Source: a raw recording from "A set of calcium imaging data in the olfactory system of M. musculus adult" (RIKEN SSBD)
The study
Two-photon GCaMP imaging in living adult mice, at several stages from sensory neurons to mitral/tufted cells, compares activity during nasal airflow (natural breathing, artificial sniffing or continuous flow) and during odors at several dilutions.

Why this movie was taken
It is one of a series pairing benzaldehyde or valeraldehyde with periodic or continuous airflow; another file has the same caption. It shows mitral/tufted cells of the olfactory bulb, probably dendrites in glomeruli (inferred); GCaMP variant not recorded. Odor: benzaldehyde 1:100; airflow: one artificial sniff per 0.6 s (both inferred from labels, the airflow also from signals). Stimulus times are not recorded; odor onset near 54 s is inferred from other sampled trials, and its end is unknown. Both panels show the same 509 x 24 µm strip, 0.66 µm per pixel before 3x enlargement. Top: fluorescence (gray). Bottom: dF/F against the mean of 47-52 s, blurred 4 µm: black no change, red +30%, yellow +80%, white +150% or more, blue -25%, cyan -50%. The 207 frames, 0.106 s apart, each average 3 scans and cover 47.0-68.8 s of a 76 s recording. No motion or bleaching correction; detector offset not subtracted, so dF/F is approximate.

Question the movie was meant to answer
Does mitral/tufted fluorescence change during benzaldehyde delivery with periodic airflow, and if so where, when and in which direction?

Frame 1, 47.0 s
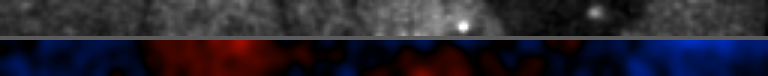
Mitral and tufted cells, the output neurons of the olfactory bulb, are probably seen here through their apical dendrites. Each cell typically sends one tuft into a single glomerulus, where axons of sensory neurons sharing one odorant receptor release glutamate onto it. Periglomerular and short-axon cells shape that input, while granule cells inhibit the output neurons deeper in the bulb. GCaMP brightens as calcium enters during depolarization and spiking, and decays over hundreds of milliseconds, so it smooths activity. Airflow alone can drive the pathway, partly because many sensory neurons are mechanosensitive, so a glomerulus may follow each sniff without odor. The experiment asks how benzaldehyde changes that rhythm: by adding excitation, suppressing activity or shifting its timing.

Now, about 7 s before the inferred odor onset, the network is already active and uneven. Textured neuropil patches, the width of glomeruli, are separated by a dim gap, and two compact bright spots may be cell bodies. One patch about 95 µm wide sits modestly above its own baseline mean, while the patch beyond the dim gap sits below its mean. These territory-wide differences suggest glomeruli at different phases of a sniff-driven cycle, although one frame cannot separate rhythm from spontaneous fluctuation.

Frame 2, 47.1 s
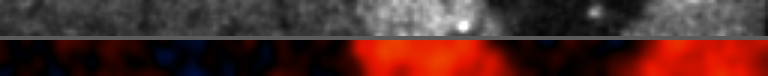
The mitral and tufted tufts of two separate glomeruli probably fire a near-synchronous burst here, well before the inferred odor onset. Within about 0.1 s, fluorescence rises to roughly 35% above baseline across the central patch, about 100 µm wide, and to nearly 30% across the patch beyond the dim gap, which had been below its mean. The gap stays near baseline, so a global shift in brightness or focus is unlikely. A shared drive reaching both glomeruli, probably one artificial sniff, fits better than activity spreading through the tissue.

Each patch brightens almost throughout, up to a fairly sharp border. Sister output cells share the same sensory axons, and in other work glutamate spillover and gap junctions further synchronize their tufts.

Meanwhile the patch that was modestly raised falls back to about baseline. This supports different response phases between glomeruli, though a single rise does not yet establish a rhythm.

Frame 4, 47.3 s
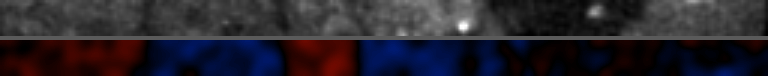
The burst ends in the two co-active glomeruli while other tufts take their turn. The central patch falls from about 35% above baseline to slightly below it in roughly 0.2 s, and the patch beyond the dim gap returns to about baseline. So brisk a fall suggests that firing stopped abruptly and calcium was cleared quickly, probably helped by periglomerular and granule cell inhibition. The baseline mean includes the bursts, so the dip may be only the trough between sniffs rather than net suppression.

Meanwhile a narrow patch about 45 µm wide, directly beside the central one, has risen by about 10%, and the farthest patch on that side rises more weakly. The patch between these two sinks below its mean. A low glomerulus flanked by raised ones, with sharp borders, argues against a spreading wave and strengthens the case for glomerulus-specific phases. Those offsets could come from different sensory input timing or local inhibition; all of this still precedes the inferred odor onset.

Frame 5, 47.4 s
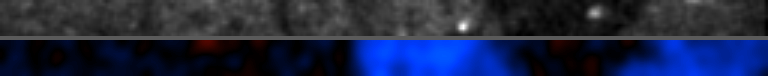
The two glomeruli that fired together now fall silent together, as expected between bursts set by one shared drive. Calcium in the central tufts drops to about 25% below the mean and in those beyond the dim gap to nearly 20% below within about 0.1 s, while most of the gap stays near baseline, arguing against a global loss of signal. Output cells have probably stopped firing and are clearing calcium, perhaps helped by feedback from periglomerular and granule cells. Because the mean includes earlier bursts, this trough probably lies nearer the true resting level and need not mean active suppression. From the 47.1 s peak, central fluorescence has nearly halved, a large swing without odor.

The narrow glomerulus beside the central one returns to about baseline, so its raised phase was brief. Its low neighbor recovers toward its mean. These glomeruli therefore follow different time courses, consistent with sniff phases, but a repeat is still needed to show rhythm.

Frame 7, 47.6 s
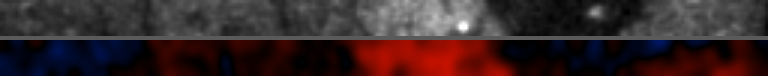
The central glomerulus's output cells fire a second burst about 0.6 s after the first began, the first good evidence of rhythm. After a trough lasting roughly 0.2 s, tuft fluorescence climbs within about 0.1 s from nearly 30% below the mean to about 20% above it. The glomerulus beyond the gap rises in the same step, from a similarly deep trough to slightly above its mean, so it may be driven more weakly or be lagging. The return without odor, at the inferred sniff interval, fits sensory axons delivering glutamate with each airflow pulse.

Phase differences also appear to recur. A patch about 90 µm wide, the one that was low at 47.3 s, rose modestly about 0.1 s before this burst, while its outermost neighbor dipped and remains slightly low. Early activation could reflect sensory input timing or a lower firing threshold, perhaps with local inhibition delaying others. One repeat supports sniff locking but does not rule out an intrinsic bulb oscillation.

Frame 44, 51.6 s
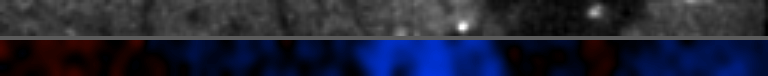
The output cells have settled into a stable, repeating sequence of about 0.6 s, the inferred sniff interval, and the odor has probably not yet arrived. The 90 µm glomerulus peaks near 51.1 s while the central tufts are still about 25% below the mean. The central glomerulus and the one beyond the gap then rise abruptly together, peaking near 51.3 s at about 30% and 25% above it, roughly 0.2 s after the 90 µm glomerulus. The outermost glomerulus peaks weakly another 0.15 s later, and now it remains slightly raised while the central tufts are low again. The order seen around 47 s is thus preserved, with little sign of the bursts adapting; the dim gap shows almost no rhythm.

Such steady timing favors airflow pacing over spontaneous fluctuation, though it cannot exclude an intrinsic oscillation. The fixed lags probably reflect sensory axons activated at different moments in the sniff, sharpened by periglomerular inhibition. Early and late glomeruli could also contain different proportions of tufted and mitral dendrites, since the two cell types lock to sniffing differently in other work (PMC7378796). The sniffs themselves are not recorded, so 'early' means only relative to the central burst. This rhythm is the reference against which odor must be judged.

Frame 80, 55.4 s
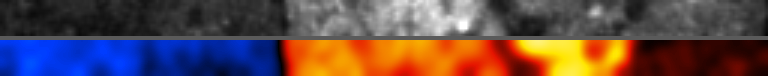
Benzaldehyde has probably reached the nose near 54.7 s, and it splits the network into excited and suppressed glomeruli. Output-cell tufts in the narrow, central and beyond-gap glomeruli climb to about 110%, 65% and 75% above the mean by 54.9 s, far exceeding their sniff-driven peaks. The dim gap, which earlier notes took for inactive tissue, contains a sharply bordered glomerulus that goes from baseline to about 150% in roughly 0.3 s; its low baseline inflates that percentage. This odor probably activates its receptor, whereas airflow barely did.

Timing changes too. The central tufts are already 40% up at a point where each earlier cycle had them in a trough, about 0.1 s ahead of the others, as if strong input brought them to threshold sooner. They then stay near 50-65% without separate bursts, suggesting prolonged input. The other three excited glomeruli still pulse with the sniff: the narrow one drops to about 30% between peaks, the gap one to about 85%, and the one beyond it to about 8%.

The 90 µm and outermost glomeruli sink to about 20% below their means. Lateral inhibition through short-axon, periglomerular or granule cells is possible, but in other work suppressed output-cell tufts nearly always showed reduced glutamate input as well (PMC8059884), so weaker sensory drive is an equally good explanation.

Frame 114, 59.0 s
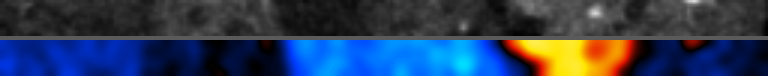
Benzaldehyde's first excitation reverses within a few sniffs in the narrow and central glomeruli: their output cells go from strongly active to nearly silent. The narrow tufts give shrinking pulses, about 100%, 50% and 10% above the mean, and are then quiet; the central tufts sink through their mean near 56 s with only faint ripples. By 59.0 s both stay roughly 30-40% below the mean throughout a sniff cycle, slightly below their pre-odor troughs, with no burst. Losing even the airflow response fits sensory axons that adapted after strong drive, as in prolonged odor exposure (PMC4585128), since odor and mechanical stimuli share the cAMP cascade in other work. Granule or periglomerular inhibition, or depolarization block, could also contribute. In a continuous-airflow trial of this series the narrow glomerulus kept pulsing throughout the odor, so its silencing depends on how air and odor are combined.

Odor probably persists, because the gap glomerulus pulses from about 55-85% to 150% above the mean at every sniff. The glomerulus beyond it swings from slightly below the mean to about 70-90% above it, so this once-synchronous partner of the central tufts has uncoupled from them.

The 90 µm glomerulus was never silenced. Its pulses grow to about 25% from peak to trough, larger than before odor, but they now peak in step with the beyond-gap glomerulus instead of about 0.2 s ahead. Inhibition driven by the excited glomeruli could delay it. The outermost tufts pulse weakly and stay below their mean.

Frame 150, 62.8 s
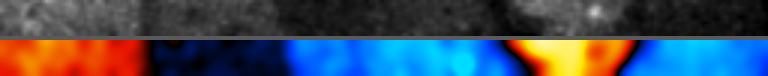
The odor response reorganizes within about half a second near 60.8 s, in several glomeruli at once, and the odor has probably just ended. Until then the gap and beyond-gap output cells had pulsed with every sniff, ten times in about 6 s. The beyond-gap tufts then fall from about 65% above the mean to 30% below it between 60.4 and 61.0 s, and stay flat near 37% below. Because they kept responding until this switch, losing an adapted odor drive suits them better than gradual silencing, although inhibition could add to it. Other trials of the series, including ones with valeraldehyde, change at the same time, which supports a common valve closing.

The outermost tufts switch the opposite way, from below their mean to pulses of about 40% above it every 0.6 s, so airflow is still pacing the bulb and its loss cannot explain the silence. Such inverted responses after odor are known in mouse output-cell tufts (PMC13066794); release from inhibition or rebound excitation could produce them. The 90 µm glomerulus dips briefly, then pulses weakly about 0.3 s before the outermost one, back at its pre-odor timing.

The gap glomerulus dips to about 55%, then climbs to a plateau near 100% with only weak pulsing, so its cells remain active after the rhythmic odor drive stops. Sensory axons that keep firing are one explanation, and a little lingering odor is another. The central and narrow glomeruli stay silent, about 40% and 30% below the mean.

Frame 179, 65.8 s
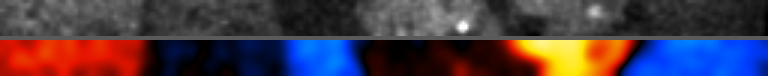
The central glomerulus's output cells escape silence and again burst with the airflow, their first recovery since benzaldehyde probably suppressed them. Recovery builds over about four sniffs, from faint pulses 25% below the mean at 63.6 s to peaks about 30% above it at 65.4 s, with troughs near 30% below, close to the pre-odor range. The compact bright spot there, nearly dark at 62.8 s, recovers too, arguing against bleaching or lasting damage.

The bursts do not return to their old place in the sniff sequence. Before odor they peaked about 0.15 s before the outermost glomerulus; now they peak about 0.2 s after it, a shift of roughly half a sniff, while the outermost tufts keep almost their earlier timing. The central tufts may be driven by a different part of the airflow cycle, or inhibition may hold them back. In valeraldehyde trials, where they are not silenced, their timing does not shift, which ties the change to their response to benzaldehyde.

Recovery is local. The narrow glomerulus and the one beyond the gap glomerulus stay about 30% below the mean with hardly any pulsing. Sensory axons of each receptor type probably recover from adaptation at different rates, though fading inhibition or relief from depolarization block could also contribute. The 90 µm glomerulus goes the other way: its weak pulses fade just as the central bursts return, perhaps because those bursts recruit inhibition.

The gap glomerulus stays about 90-100% above the mean with only weak pulsing, so a long aftereffect persists.

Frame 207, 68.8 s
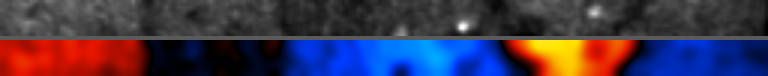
The glomerulus beyond the gap is beginning to follow airflow again, weakly but at its old point in the cycle. Its tufts, almost flat about 30% below the mean at 65.8 s, now pulse from about 30% to 10% below it, growing sniff by sniff. They peak about 0.3 s from the central bursts, with which they were nearly synchronous before odor. Measured against the steady sniff interval it is the central glomerulus that has moved, by about half a cycle, while the beyond-gap tufts return to where they were. Their sensory axons probably recover from adaptation without a change in timing; the displaced central burst must have another cause, such as altered sensory drive or new inhibition during its former phase.

The central tufts keep bursting every 0.6 s. Their peaks rise to about 45% above the mean near 66.6 s and then decline to about 20%, and they are now back in a trough 30% below it. The outermost tufts, peaking about 30% above, roughly alternate with them. The narrow glomerulus still hardly pulses but creeps up from 30% to 20% below the mean, and the 90 µm one stays flat.

The gap glomerulus slowly sags from about 90% to 70% above its mean, with weak pulses in step with the central bursts. It has been brighter, so indicator saturation is unlikely; persistent sensory firing or lingering odor could sustain it. Airflow timing is therefore returning glomerulus by glomerulus, without restoring the pre-odor pattern.

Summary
Mitral and tufted cells receive glutamate from sensory axons in their glomeruli, while local interneurons limit and time their firing. From 47 to 54.6 s, tufts probably followed each artificial sniff. The central glomerulus and the one beyond the dim gap burst together every 0.6 s; the 90 µm glomerulus peaked about 0.2 s earlier and the outermost 0.15 s later.

At about 54.7 s the previously quiet gap glomerulus switched on, reaching about 150%. The central, narrow and beyond-gap glomeruli also surged, while the 90 µm and outermost ones dropped below their means. The narrow and central tufts then faded over a few sniffs and were silent by 59.0 s. The 90 µm glomerulus kept pulsing, but in step with the beyond-gap one.

The gap and beyond-gap glomeruli gave ten strong pulses. Near 60.8 s everything switched within about half a second, probably because the odor ended: the beyond-gap tufts fell silent, the outermost ones began strong airflow bursts, and the gap glomerulus settled onto a plateau. Central bursts returned from 63.6 s, displaced by about half a sniff; weak beyond-gap pulses returned by 66-67 s at their old phase. The narrow glomerulus barely recovered.

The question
Yes. Mitral/tufted fluorescence changes strongly, in both directions, and each glomerulus follows its own time course. The frames from 47.0 to 51.6 s show the airflow rhythm alone. Frames near 54.8 and 55.4 s show excitation in the gap, central, narrow and beyond-gap glomeruli and a fall in the 90 µm and outermost ones. Frames at 59.0 and 62.8 s show silencing and the switch between them, and 65.8 and 68.8 s show partial recovery. The movie answers where, when and in which direction clearly. A second trial with the same caption repeats the whole sequence, and valeraldehyde on apparently the same strip gives a different pattern, so much of it belongs to benzaldehyde. Odor timing is still inferred, and no odor-free trial was available.

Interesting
1. The gap glomerulus switches near 61 s from odor-driven pulses to a plateau that sags slowly to the end. The same plateau follows benzaldehyde in continuous airflow, whereas valeraldehyde excites this glomerulus only weakly and leaves almost none. Its cells may carry an afterresponse from persistent sensory firing or a little lingering odor. The switch is clear, its cause uncertain. Logging odor concentration while imaging sensory axons would test this.

2. Glomeruli excited by benzaldehyde do not go quiet together. The narrow and central ones fade during the odor, the beyond-gap one only at its presumed end, and the outermost, lowered by odor, rebounds then. Inverted activity after odor is known in these cells (PMC13066794). Sensory adaptation or inhibition could explain it; the contrast is firm, the mechanism a guess. Axon imaging would separate input loss from inhibition; voltage recording would detect depolarization block.

3. The central glomerulus resumes bursting about half a sniff away from its old phase, while the beyond-gap and outermost ones stay near theirs. Odor history may reset sniff timing in one glomerulus. The shift repeats in the second benzaldehyde trial and is absent with valeraldehyde, so I am fairly sure of it. Longer recordings, sensory-axon imaging and local blockade of inhibition would show how long it lasts and what causes it.

